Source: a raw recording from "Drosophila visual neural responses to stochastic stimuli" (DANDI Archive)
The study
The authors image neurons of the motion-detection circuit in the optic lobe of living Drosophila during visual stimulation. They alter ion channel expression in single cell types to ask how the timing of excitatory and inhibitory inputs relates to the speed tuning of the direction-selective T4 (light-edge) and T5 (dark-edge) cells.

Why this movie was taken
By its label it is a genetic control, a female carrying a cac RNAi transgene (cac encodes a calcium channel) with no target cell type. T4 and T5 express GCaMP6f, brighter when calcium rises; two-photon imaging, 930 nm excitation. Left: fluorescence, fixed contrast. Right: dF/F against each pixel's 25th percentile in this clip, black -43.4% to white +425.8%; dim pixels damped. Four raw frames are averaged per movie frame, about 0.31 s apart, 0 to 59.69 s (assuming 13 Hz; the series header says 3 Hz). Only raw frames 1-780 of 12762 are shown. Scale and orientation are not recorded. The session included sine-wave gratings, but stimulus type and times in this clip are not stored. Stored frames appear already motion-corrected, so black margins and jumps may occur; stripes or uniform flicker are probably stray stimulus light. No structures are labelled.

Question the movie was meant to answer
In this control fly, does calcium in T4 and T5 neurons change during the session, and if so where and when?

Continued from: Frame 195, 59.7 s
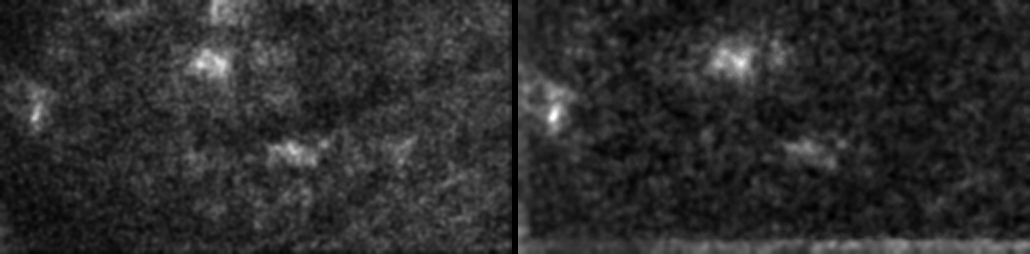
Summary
T4 and T5 dendrites compare excitation and inhibition from neighbouring points in space. Known work says preferred motion depolarizes them, opens calcium channels and drives terminals in four direction-specific layers [PMC7069908]. Here the GCaMP6f-filled processes rested near baseline until about 8.3 s, apart from a weak local rise at 3.7-4.0 s. A group beside the oblique strip was then strongly active until about 10.8 s. Four times, calcium crossed nearly the whole imaged band as neighbouring groups lit and faded in turn: at 11.1-14.8 and 23.4-26.2 s in one direction, and at 32.6-36 and 44.9-48.0 s in the other. The first pair ran through the deeper part of the band, the second pair close to the strip. Between them, small groups stayed active in place: a pair at 16.3-20 s, a streak across the strip at 34.8-37.5 s and a patch there at about 40.6-43.4 s. After quiet from about 51 s, activity resumed at 56.9 s, and by 59.7 s the site where the first wave began was lit again.

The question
Yes. Calcium changes, in small groups of processes within the band and in patches across the strip, and most clearly in the four travelling waves. The neuropil shifts sideways by only about 1-2% of the field and still matches its resting pattern once realigned, so movement cannot produce the waves, though small depth changes may affect amplitudes. Three of four other control flies show waves in matching directions at the same clip times; the fourth shows none, perhaps because its plane or responses differ. Shared timing makes a visual response very probable, although stimulus records are absent. Background lifts at about 8.3, 32.5 and 56.8 s probably mark stimulus bouts. Exact times depend on the assumed 13 Hz, and T4 and T5 cannot be separated. One control clip says nothing about the effect of cac loss.

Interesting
1. Waves in opposite directions follow parallel but separate tracks, here and in at least two other control flies. This could be direction-selective T4/T5 layers driven by edges moving opposite ways across a retinotopic map. I am confident of the order and tracks, less so of which layers they are. Align with stimulus records, and mark layers with a structural label.

2. Each pair of same-direction waves is about 12.3 s apart, background lifts come about 24 s apart, and a patch near the ring-like probable cell body rises after each lift (about 10, 33.5 and 58 s). A repeating stimulus set, perhaps alternating light and dark edges, would explain this. Confidence is moderate. T4-only and T5-only imaging would test the contrast idea.

3. Sites in a wave collapse within about a second, but the pair at 16-20 s and the groups across the strip last three seconds or more. This could mean slower or repeated drive, or different calcium clearance between compartments. Confidence is low. Label single cells sparsely, deliver brief identical flashes, and compare decay in dendrites and terminals.

